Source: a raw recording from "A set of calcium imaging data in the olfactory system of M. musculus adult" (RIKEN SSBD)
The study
The authors use in vivo two-photon GCaMP imaging in adult mice to record olfactory sensory neurons (cell bodies and axon terminals) and mitral/tufted cells, comparing activity during nasal airflow and during odors at several dilutions.

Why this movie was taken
It is one of a series of repeated trials in the same field (anterior1) at airflow rates including 50, 100, 200 and 300 (probably mL/min); this is rate 100, trial 3. It films sensory neuron axon terminals in olfactory bulb glomeruli; the GCaMP variant is not recorded. Both panels show the same 509 x 509 µm field (1.99 µm per pixel). Left: fluorescence in gray, lightly smoothed. Right: dF/F against the mean of 0-9 s, with 4 µm blur: black no change, red +12%, yellow +32%, white +60% or more, blue -10%, cyan -20%. There are 104 frames, 0.429 s apart, 0.0 to 44.2 s, as a 3-frame running mean. Airflow times are not recorded; onset near 13 s is only an inference from other trials of the series, and the end is unknown. There is no motion, bleaching or detector-offset correction. Single sniffs cannot be resolved, and fast flicker or banding may be aliasing.

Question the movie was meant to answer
Does the calcium signal in the sensory axon terminals change during nasal airflow at this rate, and if so, where and when?

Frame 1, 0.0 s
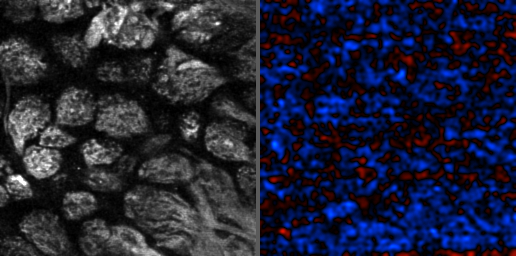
The axons of olfactory sensory neurons end here in glomeruli, the compact, finely textured patches of GCaMP-filled terminals. Dark gaps between them probably hold unlabelled periglomerular cells, other processes and vessels, while axon bundles of the nerve layer stream among the glomeruli on one side of the field. From other work, neurons expressing the same odorant receptor converge on the same few glomeruli, so each patch reports roughly one receptor channel. Spikes arriving from the nose open presynaptic calcium channels; calcium brightens GCaMP and triggers glutamate release onto mitral, tufted and periglomerular cells, some of which inhibit the terminals in return.

The experiment asks whether nasal airflow alone drives these terminals. Many sensory neurons are known to respond to mechanical stimulation through the cAMP cascade also used for odors, although airflow could also carry trace odors.

At present the terminals appear to be at rest, within the baseline window. Their varied brightness probably reflects resting calcium, indicator level and depth rather than activity alone. Changes are small and mostly ignore glomerular borders, as expected from noise. One small glomerulus sits coherently slightly below its own baseline mean, perhaps a slow fluctuation in ongoing input, though one frame cannot establish that.

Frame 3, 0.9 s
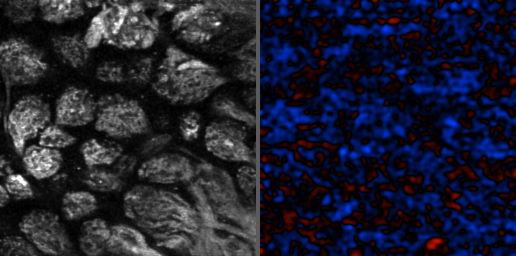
The sensory terminals remain at rest: no glomerulus rises as a unit, so spike-driven calcium entry shows no coordinated change across the receptor channels. The patches keep their brightness and fine texture, and most weak fluctuations have rearranged without respecting glomerular borders, which argues for noise rather than shared input.

The small glomerulus noted earlier is still slightly below its baseline mean, though less uniformly. Its axons may be recovering from a brief lull in spontaneous firing, but neighbouring frames share data through the running mean, so this persistence is weak evidence.

A compact spot near the lower edge of the large striated glomerulus, beside the nerve-layer axons, is now modestly above baseline. It could be calcium in a small group of axons or terminals, but slight tissue movement or noise could produce the same spot, and it has appeared only at the end of this interval. It does not yet count as a response.

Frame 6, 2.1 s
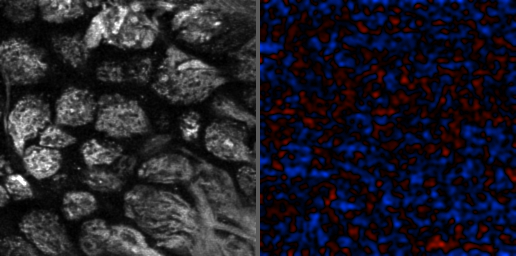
The sensory terminals are still at rest: no glomerulus gains calcium as a unit, and their brightness and texture hold. A faint rise through the upper and middle field crosses glomeruli and the dark gaps alike, in roughly horizontal bands. Input through separate receptor channels should follow glomerular borders, so this is more likely scan-timed flicker or a small shared fluctuation than axonal firing.

The small glomerulus no longer sits below its baseline mean, so its apparent lull was brief, or was only noise.

The spot at the lower edge of the large striated glomerulus is still there at about 5% above baseline, briefly extending sideways toward the nerve-layer axons before becoming patchier. It coincides with a small compact patch of bright terminals and has now outlasted the frames shared by the running mean, which weakens random noise as the explanation. Lateral displacement stays below 0.1 µm, too little to explain it easily, so a few spontaneously active axons may be raising calcium there. It remains far smaller than a glomerulus-wide response.

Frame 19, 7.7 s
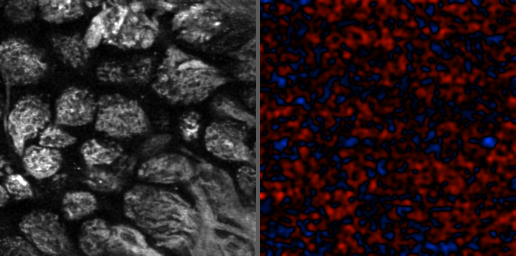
The sensory terminals are still at rest, with no receptor channel recruited on its own. From about 5 s the field moves from mostly just below to mostly just above its baseline mean and stays there. This weak rise crosses glomeruli, nerve-layer axons and dark gaps alike, partly in horizontal bands. Separate receptor inputs should follow glomerular borders, so a slow drift in illumination, detection or focus is likelier than firing, although a small shared rise in resting calcium cannot be excluded.

Two compact groups of terminals change on their own. The patch below the large striated glomerulus dips to about 5% below baseline near 6 s and then returns. In the glomerulus at the field edge next to the axon-rich territory, a bright core rises to about 7% above baseline near 4 s and falls to about 8% below by 7.3 s, while the surrounding terminals hold steady. Both wander more than most equally bright areas do, and lateral displacement stays below 0.1 µm, so spontaneous firing in some of their axons is likelier than movement, though a focus shift is not excluded.

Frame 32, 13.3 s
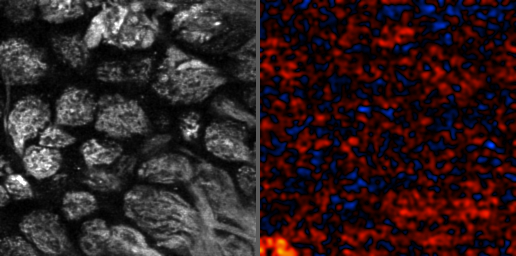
The first clear response begins: sensory axons are now loading their terminals with calcium in more than one receptor channel. The dim glomerulus in the corner, beyond the large patch beside it, is at baseline at 12.9 s and about 10-20% above it by 13.3 s. The rise is compact and keeps to this glomerulus, as expected if axons sharing a receptor fire together and open presynaptic calcium channels. Its timing fits the inferred airflow onset, but cannot separate mechanical drive from trace odor.

In the same frame the large striated glomerulus, the small patch at its lower edge and the terminals in the axon-rich territory beside it also rise by about 5-10%, while a neighbouring glomerulus and the small round one stay flat. This selectivity argues for early input rather than banding. The frame is scanned line by line, so the channels that seem to lead may only have been sampled later in the same sweep. Most other glomeruli stay quiet.

A glomerulus at the opposite end of the same field edge has been about 5% raised since 11.6 s, probably from spontaneous input or shared flicker. The field-wide rise dips near 9.4 s without returning to baseline.

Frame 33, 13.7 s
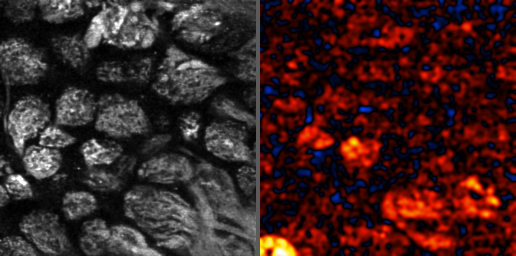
Calcium entry is now evident in several receptor channels, while the corner glomerulus climbs to roughly 25-40% above baseline. Two small glomeruli near the middle of the field join within one frame: the brighter reaches about 15-30%, and its neighbour rises less. Both keep to their own borders, and the glomerulus just beneath that neighbour stays near baseline, so the sensory axons are being recruited selectively rather than the whole field brightening.

The large striated glomerulus now rises by about 10-20% within its outline, and the small patch at its lower edge by nearly 15%. Patches also brighten in the axon-rich territory beside it, where calcium may be rising in terminals or passing fibres. The large glomerulus beside the corner one gains a few percent too.

This near-synchronous start fits a shared nasal stimulus, with receptor channels differing in sensitivity. The corner glomerulus and the striated one reach similar fractions of their rise together, and the mid-field pair, lying earlier in each scan sweep, follow by one frame; the corner's lead therefore probably reflects its larger response, line-by-line scanning and the running mean, not earlier firing. Mechanical drive and trace odor remain possible.

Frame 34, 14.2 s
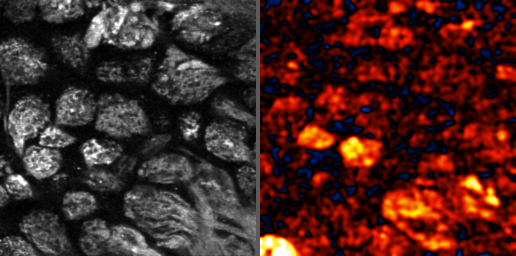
Calcium keeps building in the terminals already recruited, so their receptor channels are still under drive. The corner glomerulus averages nearly 50% above baseline and exceeds the 60% ceiling over about a third of its area. The two small mid-field glomeruli climb to about 20-35%, while the glomerulus beneath the weaker one stays near baseline. Repeated bursts of spikes probably add calcium faster than the terminals clear it, although slow GCaMP kinetics and the running mean would also stretch a faster rise.

The large striated glomerulus reaches about 15-30%, most strongly along bands in its lower part, so its axons or terminals are not loading equally. In the axon-rich territory beside it, the same patches strengthen to roughly 30-45%, with quieter gaps between them. Lateral displacement stays near 0.1 µm, so real calcium entry in selected terminals or fibre bundles is the better explanation.

Weaker channels are joining. The small glomerulus at the opposite field edge starts to rise, as do the bright core of the glomerulus next to the axon-rich territory, the patch below the striated glomerulus and a faint spot below the quiet glomerulus. The large glomerulus beside the corner one is modestly raised, by about 5%.

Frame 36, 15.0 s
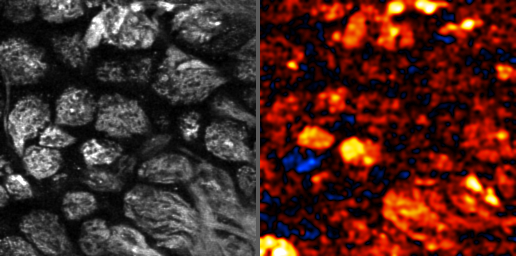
The early-responding channels have stopped climbing while others join, so input across the receptor map is staggered. The corner glomerulus stays strong but less of it exceeds 60%. The two mid-field glomeruli and the large striated one peak near 14.6 s, then level or ease slightly. Calcium clearance may now match or exceed entry, through lower firing, sensory adaptation or presynaptic inhibition, though a sniff cycle could also contribute.

At the upper field edge, two small bright patches climb steadily to about 45-60%, and the large bright cluster below them reaches roughly 20-30% in separate lobes. Their later rise suggests less sensitive or slower channels or sub-groups of axons.

The glomerulus beneath the weaker mid-field one now falls about 5-10% below baseline, mainly in its upper part, without having risen first. Its terminals may be losing spontaneous input, or be inhibited by periglomerular cells through GABA-B or dopamine D2 receptors, both known to inhibit olfactory nerve terminals (PMC7304284). The large glomerulus beside the corner one also turns down after its small rise near 14.2 s. Lateral tissue movement is too small to produce these falls.

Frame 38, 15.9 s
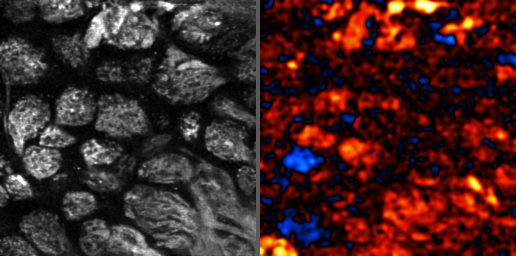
The first-recruited channels are now losing calcium: clearance exceeds entry in their terminals, so their drive has probably weakened within about two seconds. The two mid-field glomeruli fall from roughly 25-30% to about 12%, and the corner and large striated glomeruli also decline. Sensory adaptation, presynaptic inhibition or a sniff-cycle trough could cause this. The two patches at the upper edge stay near 45-60%, so the decline is not uniform.

Meanwhile, suppression deepens and spreads. The glomerulus beneath the weaker mid-field one is now about 10% below baseline across most of its outline. The large glomerulus beside the corner one follows, more patchily, having first been weakly excited. Axons may be losing spontaneous firing in the nose, or active neighbours may be recruiting inhibition onto the terminals; proximity alone cannot decide.

In the glomerulus near the upper field edge, toward the nerve-layer side, one part gains calcium while an adjoining part loses it. The same pattern recurs in repeat trials, and lateral displacement is below 0.1 µm, so subsets of its terminals probably respond in opposite directions, although a stimulus-locked focus change cannot be excluded.

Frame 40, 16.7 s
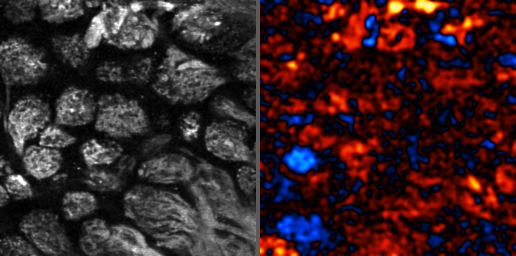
The first-recruited channels keep losing calcium while suppression strengthens, so excitation and suppression follow different time courses. The large striated glomerulus drops from about 10-15% to a patchy 5%, most of it by 16.3 s, the two mid-field glomeruli fade to roughly 8-10%, and the corner glomerulus weakens to about 12%. Clearance probably outpaces entry as firing drops, through adaptation or inhibition. The two upper-edge patches ease from their peak but still average about 40%, arguing against a simple end of stimulation for every channel.

The glomerulus beneath the weaker mid-field one reaches about 12-15% below baseline, and the large one beside the corner now falls across most of its outline. This coherent filling favours reduced presynaptic calcium over a local focus shift. Slow GABA-B or D2 inhibition could outlast the excitation that recruited it, but withdrawal of spontaneous firing fits equally well.

Within the large upper cluster, two small areas between the raised lobes drop below baseline after a brief rise. They recur at the same time in repeat trials while the tissue barely shifts sideways, so some terminals there are probably suppressed too, unless the focus changes with the stimulus.

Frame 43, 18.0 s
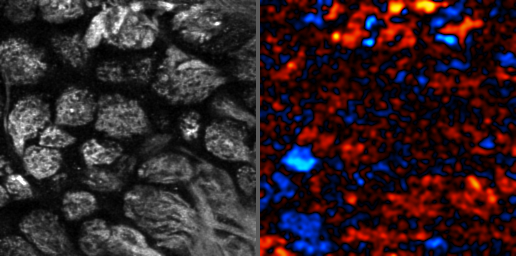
Suppression now outlasts most of the excitation. The glomerulus beneath the weaker mid-field one loses more calcium, reaching about 16% below baseline in its lower half by 18.0 s, while the mid-field pair fades to roughly 5% and the corner glomerulus to about 10%. The large glomerulus beside the corner one holds near 7% below, and the small bright one at the field edge between these two falls more clearly, though patchily.

Two groups that were excited at 14-15 s now cross below baseline: the patch at the lower edge of the striated glomerulus, and the bright core of the glomerulus next to the axon-rich territory. Excitation followed by a deficit suggests that adapting axons fire less than they did at rest.

If active neighbours were driving presynaptic inhibition, suppression should eventually weaken with them. Its deepening slightly favours reduced spontaneous firing in the nose, with terminals slowly clearing resting calcium, but long-lasting inhibition or slow GCaMP decay could also explain it. The uneven depth may reflect different axon subgroups.

The upper-edge patches have eased to about 30%, and a spot in the axon-rich territory stays raised. Weak bands across the large striated glomerulus extend beyond it, so they are not clear renewed input.

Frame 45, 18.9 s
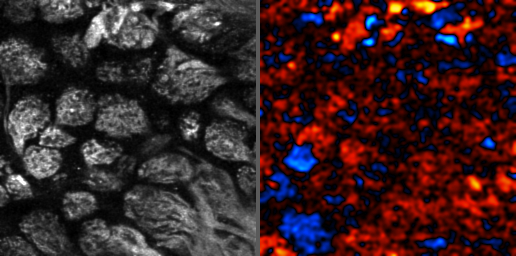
The suppressed channels begin to diverge: the glomerulus beneath the weaker mid-field one regains some calcium, its lower half rising from about 16% to 10% below baseline, while the large one beside the corner glomerulus stays near 7% below across most of its outline. A few spontaneous spikes may be returning to the first channel's axons, or presynaptic inhibition there may be easing. Meanwhile the patch below the striated glomerulus and the bright core next to the axon-rich territory sink further, to about 8-9% below.

The recovery is tentative. A faint rise fills in across much of the middle and lower field by 18.9 s, crossing glomeruli, nerve-layer axons and gaps, so a shared optical fluctuation probably accounts for part of it. The large suppressed glomerulus does not rise with it, which suggests that some of the recovery is local.

The mid-field pair hold near 5-8% and the corner glomerulus near 10%, so no channel is clearly driven again. The upper-edge patches stay near 30% and the spot in the axon-rich territory near 10%. With lateral displacement below 0.1 µm, continued firing explains these steady signals better than displaced tissue.

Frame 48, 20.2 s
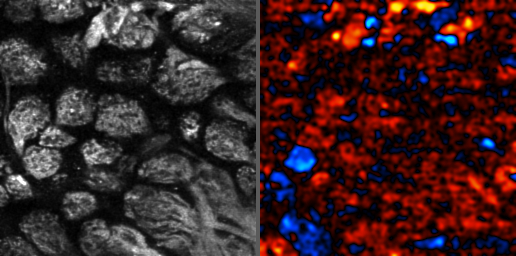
The suppressed channels change unevenly. The large glomerulus beside the corner one begins to regain calcium only weakly: its below-baseline area breaks up from about 19.7 s, clearing from much of the upper side facing the middle of the field and remaining along the opposite edge and the lower part. The one beneath the weaker mid-field glomerulus stays about 10-13% down and deepens slightly at its lower edge, so the recovery I suggested there did not continue. The bright core next to the axon-rich territory deepens to about 12% below. Spontaneous firing may be returning to some axons of the large glomerulus, or inhibition easing there, while other channels are still losing input.

The mid-field pair sink further into the field-wide flicker, as expected if their terminals are finishing calcium clearance. The spot in the axon-rich territory stays near 10%, while the upper-edge patches persist near 30%. A faint patch below the suppressed glomerulus rises again to about 12% by 20.2 s. It also rose at the onset, so weak renewed input to the same terminals is plausible, though its dim baseline makes it uncertain.

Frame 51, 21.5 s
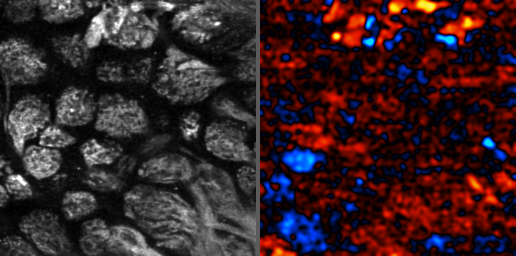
Suppression persists and still follows particular groups of terminals, while excitation stays weak. The glomerulus beneath the weaker mid-field one remains about 12% below baseline across most of its outline, and the depression extends slightly sideways past its edge. In the large glomerulus beside the corner one, the area below baseline spreads back through the middle as weak patches, so the recovery I suggested last time has not continued. The bright core next to the axon-rich territory and the patch below the striated glomerulus reach about 15% and 10% below, although both were excited at the onset. These axons probably still fire less than before the airflow, leaving resting calcium low, but lasting presynaptic inhibition remains possible.

The corner glomerulus stays near 10%, perhaps residual drive. The weaker mid-field glomerulus rises slightly, but the signal crosses its border and is close to flicker. The faint patch below the suppressed glomerulus disappears, so sustained input there is unlikely.

The spot in the axon-rich territory remains weakly raised beside the steady upper-edge patches, most simply because their axons are still being driven.

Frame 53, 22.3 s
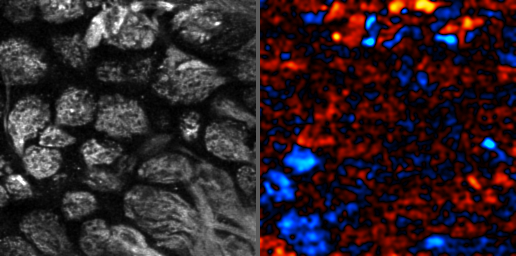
Suppression strengthens slightly in the groups of terminals that already showed it, and no new excitation appears. The small bright glomerulus at the field edge now falls about 10% below baseline across most of its outline. The large one beside the corner glomerulus fills in again, and the one beneath the weaker mid-field glomerulus deepens to roughly 13-15%. The bright core next to the axon-rich territory reaches about 18% below, and the patch below the striated glomerulus stays near 9-10%. Resting calcium in these terminals probably remains low because their axons still fire less, or because inhibition still limits calcium entry.

Part of this deepening is probably shared. The weak field-wide rise recedes over the same second, lowering glomeruli, nerve-layer axons and gaps together, but it does not explain why these groups stand out.

In the weaker mid-field glomerulus, the slight rise shrinks to a strip along its lower edge, directly against the suppressed neighbour. This may be residual input to some axons; measured lateral displacement is only 0.1-0.2 µm, so movement is a weak explanation. The corner glomerulus stays weakly raised, and the upper-edge patches barely change.

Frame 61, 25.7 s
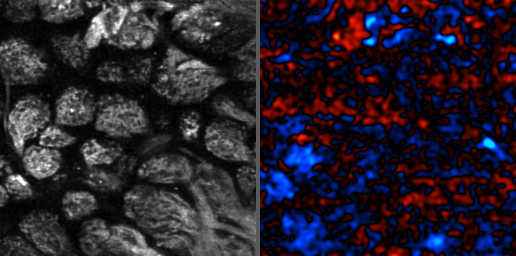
The remaining excitation now ends while suppression lasts, so many sensory terminals are left with less calcium than before the response. The corner glomerulus fades to near baseline by about 24 s. The two upper-edge patches, steady near 28% until about 22 s, fall to half by 24 s and almost to baseline by 25.7 s, and the spot in the axon-rich territory goes too. Their axons have probably stopped firing above their resting rate. In a trial of this field at rate 300, most sustained responses end together near 24 s, so airflow probably stopped at about this time. Low areas in the upper cluster persist while the excitation fades, so a simple return of shifted tissue does not explain the change.

The glomerulus beneath the weaker mid-field one reaches about 15% below baseline near 23.6-24.0 s, then recovers to about 10%. The patch below the striated glomerulus reaches its low point of about 17% near 23.6 s and begins to recover; the bright core next to the axon-rich territory stays near 19%. The large suppressed glomerulus becomes shallower and patchier, while the small bright one barely changes. Spontaneous firing may be returning, or inhibition easing. A weak dip in the lower part of the tall glomerulus above them is still close to flicker.

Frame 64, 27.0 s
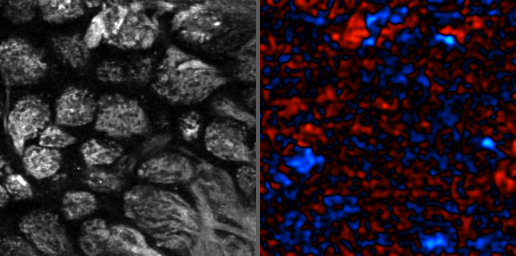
The suppressed receptor channels separate as two regain presynaptic calcium and others stay low. The small bright glomerulus at the field edge, about 10% below baseline at 25.7 s, shrinks to scattered patches by 27.0 s, and the large one beside the corner glomerulus breaks up similarly. The lower part of the tall glomerulus also returns to baseline. Spontaneous spikes are probably returning to these axons, or terminal inhibition is easing, though earlier partial recoveries reversed. The glomerulus beneath the weaker mid-field one remains about 8-10% down with its edges drawing in slightly, the bright core next to the axon-rich territory about 15%, and the patch below the striated glomerulus about 11%, so a shared optical drift cannot explain the whole pattern.

The weaker mid-field glomerulus averages only about 4% above baseline, too close to flicker to show renewed input. The small glomerulus at the opposite field edge stands out at 27.0 s, but it has been raised by about 5-10% since the onset, dipping only briefly near 25.7 s; a few of its axons may still be driven. Paired raised and low areas in the upper cluster persist, which fits slow recovery of separate terminal groups.

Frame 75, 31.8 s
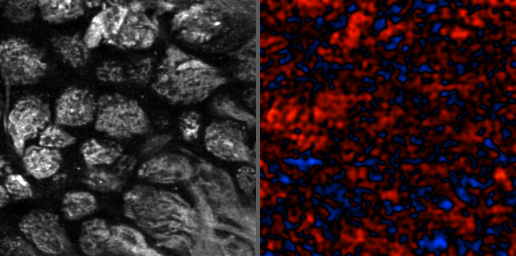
The suppressed receptor channels regain presynaptic calcium, and the terminal map moves back toward its resting pattern. The large glomerulus beside the corner one loses most of its depression by 28.8 s. The one beneath the weaker mid-field glomerulus, still about 5-7% down near 29 s, recovers to a narrow strip across its middle by 31.8 s. The small bright one clears by about 30-31 s. The patch below the striated glomerulus is mostly back near 29 s, while the bright core next to the axon-rich territory, still about 13% down then, recovers to about 5% by 31.8 s. This staggering suggests that spontaneous firing returns, or terminal inhibition eases, separately in each channel.

From 30.0 s the tall glomerulus, its round neighbour and the weaker mid-field one average about 5-6% above baseline, partly following their borders. This could be weak spontaneous or rebound input, but the grainy, striped pattern and faint rises elsewhere also fit optical drift.

The low areas in and near the upper cluster mostly fade over the same seconds, as expected if suppressed terminals there recover too. The small glomerulus at the opposite edge stays patchily raised, continuing its long weak elevation.

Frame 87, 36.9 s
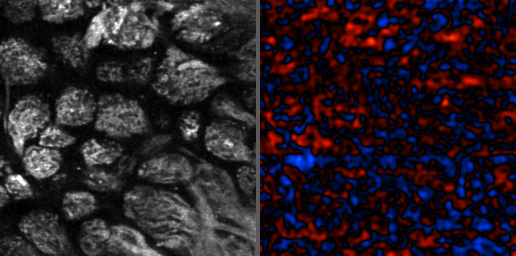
Sensory terminal calcium stays mostly near its resting level, and no receptor channel repeats the strong response. The tall glomerulus and its round neighbour lose most of their weak rise by 36.9 s, and the small glomerulus at the opposite edge fades too, as brief spontaneous input or small optical changes would.

One lobe of the large upper cluster, raised by about 7-10% on average ever since the response, strengthens slightly near 33.5 s, more in places, then weakens and becomes patchy. A few of its axons may fire spontaneously, and a spot in the glomerulus near the upper edge brightens with it; a slow focus change affecting both bright structures is also possible, because the lobe never returned to baseline.

The glomerulus beneath the weaker mid-field one did not finish recovering: it falls again to about 8% below baseline by 36.5 s, more in its upper part. Its neighbour stays raised along their shared border, and the lower field has drifted sideways by about 0.3 µm, so tissue shift may contribute alongside low spontaneous firing. From 35.2 s a weak decline crosses lower glomeruli, nerve-layer axons and gaps, probably optical drift that adds to this dip.

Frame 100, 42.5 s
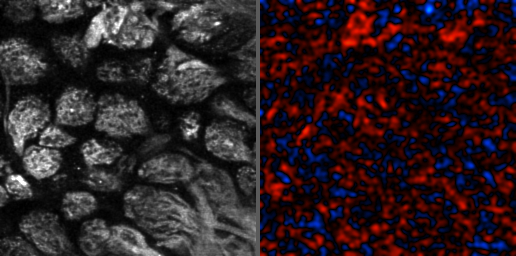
Presynaptic calcium returns close to its resting level in the last clearly suppressed receptor channel, the glomerulus beneath the weaker mid-field one. It stays about 6% below baseline on average until 38.6 s, then breaks up to scattered patches by 42.5 s. Spontaneous spikes are probably returning to its axons, or lingering terminal inhibition is ending. The rise in its neighbour shrinks to a slanted streak over the same seconds, and the lower field has drifted by about 0.3 µm, so displaced tissue could account for part of this.

No channel repeats the strong early response. The small bright glomerulus at the field edge rises locally to about 15-20% at 40.8-41.6 s, then weakens, perhaps from brief spontaneous input; it shows no renewed suppression. The small round glomerulus below the mid-field pair dips coherently at 39.5-41 s, by about 4% on average and more in its core, then recovers, as a short lull in its ongoing input might produce.

The raised lobe of the upper cluster strengthens again to about 9% on average, along with the spot in the nearby upper-edge glomerulus; slow focus drift and weak firing both remain possible. The weak decline in the lower field has reversed by 38.6 s, so it was a shared fluctuation rather than steady drift.

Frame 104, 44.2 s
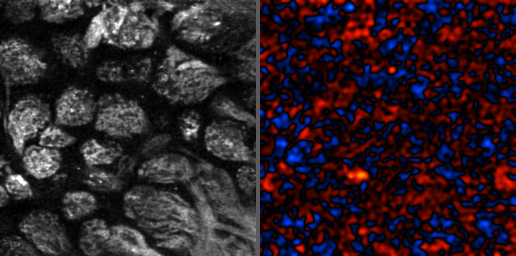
Presynaptic calcium rises late in one small dim glomerulus, just above the near end of the large striated one. The signal builds from about 43.3 s to roughly 30-35% at its brightest by 44.2 s, stays compact and fills mainly its upper part. A spontaneous burst in some of its axons probably caused it, since other channels did not join as they did near 13.5 s. It is still rising as the recording ends, and these last frames share data, so duration and cause stay open. The small glomerulus at the opposite field edge also rises weakly.

The return to rest in the last suppressed glomerulus is not quite complete: its upper part dips again to about 10% below baseline by 43.3 s, then shrinks partly. The slanted streak in its neighbour persists, so slow tissue drift competes with low firing.

Overall, terminal calcium changed selectively near the inferred onset: brief excitation in several channels, excitation followed by a deficit in others, and suppression without a clear earlier rise in a few. Whether this was airflow or trace odor remains unresolved.

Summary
Each glomerulus collects axons of sensory neurons that, from other work, express one odorant receptor. Spikes open presynaptic calcium channels, so GCaMP brightness reports each channel's input to the bulb. Until about 12.9 s the terminals stayed near rest, with weak field-wide fluctuations and small spontaneous changes. By 13.3-13.7 s the corner glomerulus, the large striated one, terminals in the axon-rich territory and the two small mid-field glomeruli gained calcium almost together. Most peaked near 14.2-14.6 s and declined from about 15 s, probably through adaptation, presynaptic inhibition or weaker drive. Two upper-edge patches rose more slowly, held near 28% until about 22 s and faded by 26 s. From 15 s, the glomerulus beneath the weaker mid-field one fell below baseline, by about 13% on average near 18 s and 15% near 24 s; a small bright one at the field edge followed. The large glomerulus beside the corner one, a patch below the striated glomerulus and the bright core of the glomerulus next to the axon-rich territory rose first and then fell below baseline. Calcium recovered unevenly, mostly between 25 and 32 s, with partial relapses. At 43-44 s one dim glomerulus brightened alone.

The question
Yes for timing and place, partly for cause. Terminal calcium changes selectively near the inferred airflow onset: the frames from 13.3 to 14.6 s show near-synchronous rises that respect glomerular borders in the corner, mid-field and striated glomeruli, while many others change little. The frames from 15.9 to 26 s show suppression in at least five groups of terminals, clearest at 18-24 s. Lateral movement stays near 0.1-0.2 µm over this time, so noise, drift or sideways shift explains the pattern poorly; focus changes were not measured. Three other trials at this rate show the same excited and suppressed places, and a trial at rate 300 shows larger, sustained excitation that mostly ends near 24 s. Airflow times are still not recorded, so an airflow period of about 13 to 24 s is an inference. The recordings cannot separate mechanical drive from trace odor, since both would grow with flow.

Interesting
1. Suppression takes two forms. The glomerulus beneath the weaker mid-field one falls without a clear earlier rise, whereas the bright core and the patch below the striated glomerulus are excited by about 15-20% and then sink 15-20% below rest. The second form suggests adapting axons that fire less than at rest; both show larger baseline fluctuations than comparable areas, as spontaneously active axons would. Presynaptic inhibition remains possible. I am confident in the calcium decrease, but not in its cause. Imaging the same axons' cell bodies, and blocking GABA-B and D2 receptors in the bulb, would separate these.

2. Channels keep different time courses: the corner and mid-field glomeruli decline within seconds, whereas the upper-edge patches last about ten. Receptor channels may adapt differently. My confidence is moderate to high because the difference repeats in the other trials at this rate, and at rate 300 the corner and mid-field channels stay active for about ten seconds too. Recorded airflow and faster imaging would show whether adaptation depends on flow rate.

3. The dim glomerulus just beneath the brighter mid-field one rises to 30-35% at its brightest point at 44.2 s, mainly in its upper part, with only a weak rise near 14-16 s. No such late event ends the other trials examined. This could be a spontaneous burst in a subset of axons. My confidence is low from one event at the recording's end; longer recordings without airflow would show whether such bursts recur.

